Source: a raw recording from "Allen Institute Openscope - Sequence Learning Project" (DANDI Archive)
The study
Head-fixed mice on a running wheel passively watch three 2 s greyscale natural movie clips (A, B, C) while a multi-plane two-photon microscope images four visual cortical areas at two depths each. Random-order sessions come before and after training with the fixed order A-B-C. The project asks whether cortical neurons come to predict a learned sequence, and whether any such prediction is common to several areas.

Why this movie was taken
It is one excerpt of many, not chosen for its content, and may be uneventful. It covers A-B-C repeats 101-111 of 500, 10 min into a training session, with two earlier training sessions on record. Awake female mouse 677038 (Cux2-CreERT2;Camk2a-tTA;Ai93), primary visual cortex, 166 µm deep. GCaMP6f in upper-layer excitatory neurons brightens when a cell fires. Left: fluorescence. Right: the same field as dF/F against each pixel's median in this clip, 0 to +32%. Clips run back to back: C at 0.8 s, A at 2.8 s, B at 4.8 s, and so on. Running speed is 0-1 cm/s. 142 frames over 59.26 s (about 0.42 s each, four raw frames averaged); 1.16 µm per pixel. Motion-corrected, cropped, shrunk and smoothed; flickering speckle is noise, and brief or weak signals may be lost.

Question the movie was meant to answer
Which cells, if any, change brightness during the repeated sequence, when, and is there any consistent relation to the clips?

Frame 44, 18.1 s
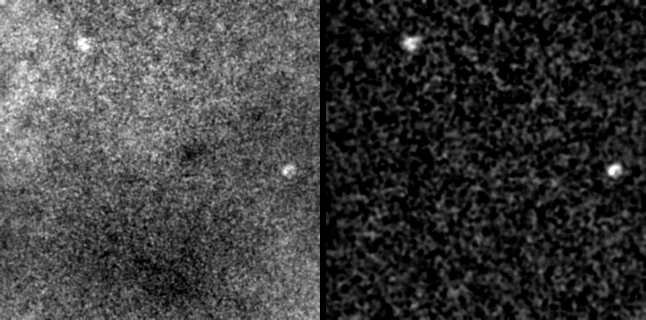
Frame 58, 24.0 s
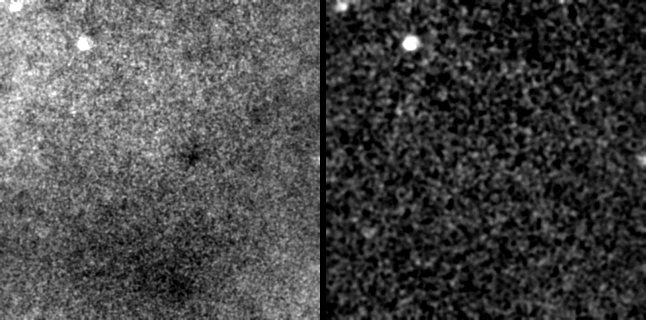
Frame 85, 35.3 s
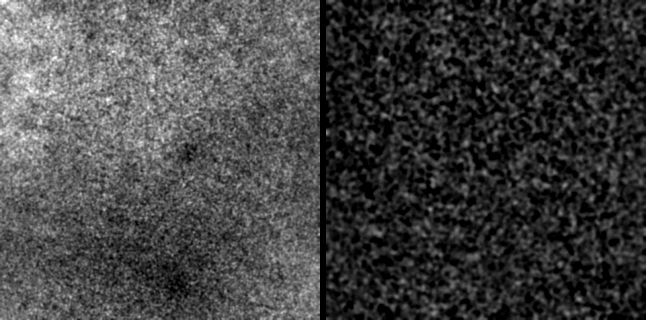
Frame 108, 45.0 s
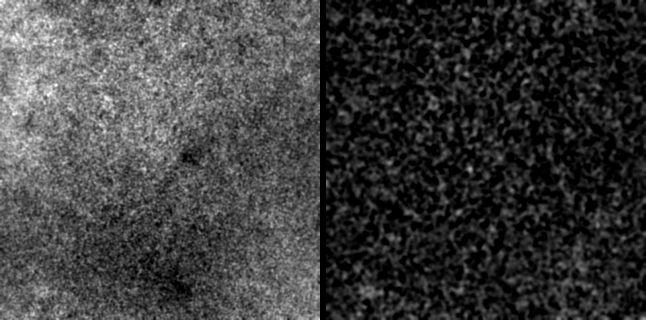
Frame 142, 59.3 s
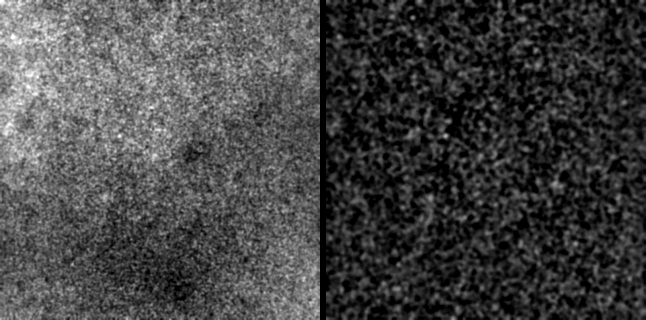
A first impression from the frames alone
Three clip-locked neurons with different preferred moments fall silent within one or two cycles while others carry on. Seen: the B cell (six consecutive B clips), the late-A neighbour (six A clips) and the A-onset cell (six A clips) have their last clear responses between about 30 and 34 s and do not return by 59 s. The edge B cell continues to 42 s and the corner cell becomes regular. Known: stable-phase, unstable-gain episodes in repeated movies have been reported across days to weeks (cited in the summary). Inference: because the dropout crosses clips and phases but spares some cells, loss of one visual input or a field-wide signal loss fits poorly. A subset-specific change of gain or state, or eye position moving the scene across receptive fields, fits better. A very small axial shift is not excluded.

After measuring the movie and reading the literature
Movie-locked cells fall silent as field quietens
In one minute from one mouse, 3 of 7 followed visual-cortex cells that had been answering fixed moments of a repeating film stopped within about one film cycle, while activity across the imaged field also fell; why is not known.

What is not known comes first: no eye, pupil or face recordings were available, so the cause of this silence is untested, and the example is one minute of one mouse.

The observation holds. In a nearly still mouse watching a much-repeated film, three upper-layer visual cortex cells answer moments in clip B, late in A and at A's onset. They respond in 6, 5 and 6 of their first six repeats and in none of the last four. Late responses average 0.000, 0.011 and -0.003 dF/F against noise of about 0.02. They are not hidden by the display, and uniform frame averaging and smoothing cannot make them stop.

The framing needs correcting. Of seven followed cells, three go silent, three weaken or become less frequent, including the edge B cell, and one, in the corner, goes from one response in six to four in four. Active cells in the field fall from 13 to 1 per six seconds, even without the three. The strength of that fall depends on the test: p = 0.0004 with independent shifts, 0.005 with block permutation, but only 0.049 when all cells are shifted together. A common decline alone does not fit all seven (p = 0.002), yet without the corner cell the misfit is not significant (p = 0.09). The claim that a special subset dropped out therefore rests on one cell.

Optical causes fit poorly. Static structure is unchanged (0.997 early to late, against 0.89 and 0.67 for other days and depths), but 1-2 µm is not excluded. Background light, probably from the monitor, cycles to the end, so the film kept playing.

The loss was not permanent. Three days later, matched by registration, the B cell answers 6 of 6 B clips, the A-onset cell 5 of 6 A clips and the late-A cell 3 of 6. Against strict stability, the A-onset cell also answers three C clips, and ten days earlier the B site was barely active and the late-A site silent. In that earlier session, 5 of 11 locked cells fired only after 16 s, about when running resumed. The three-cell dropout itself recurred in 0 of 4 other movies.

A change of state lowering gain unevenly is my best guess (about 50%); gaze is the main rival (about 25%). Running does not explain the main movie, and its correlation with activity was not significant in any movie.

No source paper was found. The nearest opened paper, PMC9481246, already shows V1 movie responses varying with pupil and running, unevenly across units; PMC8397750 shows stable timing with unstable gain. What remains new is a small single-cell example on a scale of seconds. Within 59 s of a 50-minute session, it may be ordinary waxing and waning.

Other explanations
1. Gaze or eyelid change (about 25%). For: can switch some cells off and the corner cell on. Against: corner and (42,158), with nearly the late-A cell's preferred moment, still respond at unchanged times. Not testable here.

2. Axial or lateral movement (about 7%). Lateral residual SD about 0.16 px, with no early/late offset. Early/late static images correlate 0.997 after noise correction; the positive controls, the same field in sessions at 173 and 181 µm (nominally 7 and 15 µm deeper), give 0.89 and 0.67, and early, middle and late parts of this movie match them equally. But those controls differ in day as well as depth, so sensitivity to 1-2 µm is unproven.

3. Bleaching, or the film stopping (under 2%). Background falls only about 1-2% and sharpness is flat. The background repeats every cycle to the end; its per-clip waveform is equal in dark and bright tissue, alike in three sessions of this mouse and in one of two other mice. It is probably stray monitor light (inferred).

4. Adaptation to repetition (about 8%). For: (42,158) and (186,272) fade. Against: more than 100 earlier repeats in the session, and the corner cell rises.

5. Unreliable responses with after-the-fact selection (about 8%). For: joint-rotation p is only 0.049; early responses already vary. Against: block and repeat permutations, p = 0.005.

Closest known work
Nearest: PMC9481246 (opened by keyword; eLife 2022). Same: mouse V1 responses to repeats of one natural movie vary, tied to pupil and running, and behaviour modulates units heterogeneously rather than scaling stimulus responses. Differs: Neuropixels, 30 s movies, population similarity. Left as new: only a single-cell calcium-imaging example of 3 cells stopping between successive 6 s cycles.
PMC8397750 (opened by keyword): sparse V1 movie episodes, stable in time and unstable in gain, mainly over weeks; trial-to-trial variability is noted.
PMC8397766 (opened by keyword): movie responses drift over weeks; eye movement and pupil did not explain it.
PMC9731438 (opened by keyword): the most active cells become less active between sessions days apart.
PMC8853659 (opened by keyword): human pupil-linked arousal; not close.

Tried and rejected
- Focus or xy change: no sign, while cross-session controls gave large effects; 1-2 µm not excluded.
- Background rhythm as proof of preserved neural drive: rejected as probable monitor light; used only for stimulus timing.
- Responses hidden below display threshold: rejected; disc size made no difference.
- Running within this movie: inconclusive (rho 0.39, p 0.085).
- Projection, averaging, excerpting: averaging 4 raw frames, shrinking and smoothing are uniform in time and cannot by themselves make cells stop at 33 s, though they may hide single brief weak events. The clip-median baseline is constant for each pixel. The 59 s excerpt does matter: whether this is a dropout or part of ordinary waxing and waning across 500 repeats cannot be told.
- Median contrast of the B cell falls .038 to .022 but its 20th percentile only .004 to .002, so mainly lost transients.
- A check stopped at an error after printing the response strings; the tests were completed in a check. Two windows starting at 0 s were added by hand from a check (B yes, .31; edge B no, .08).
- Edge B lies outside rec_16014709.

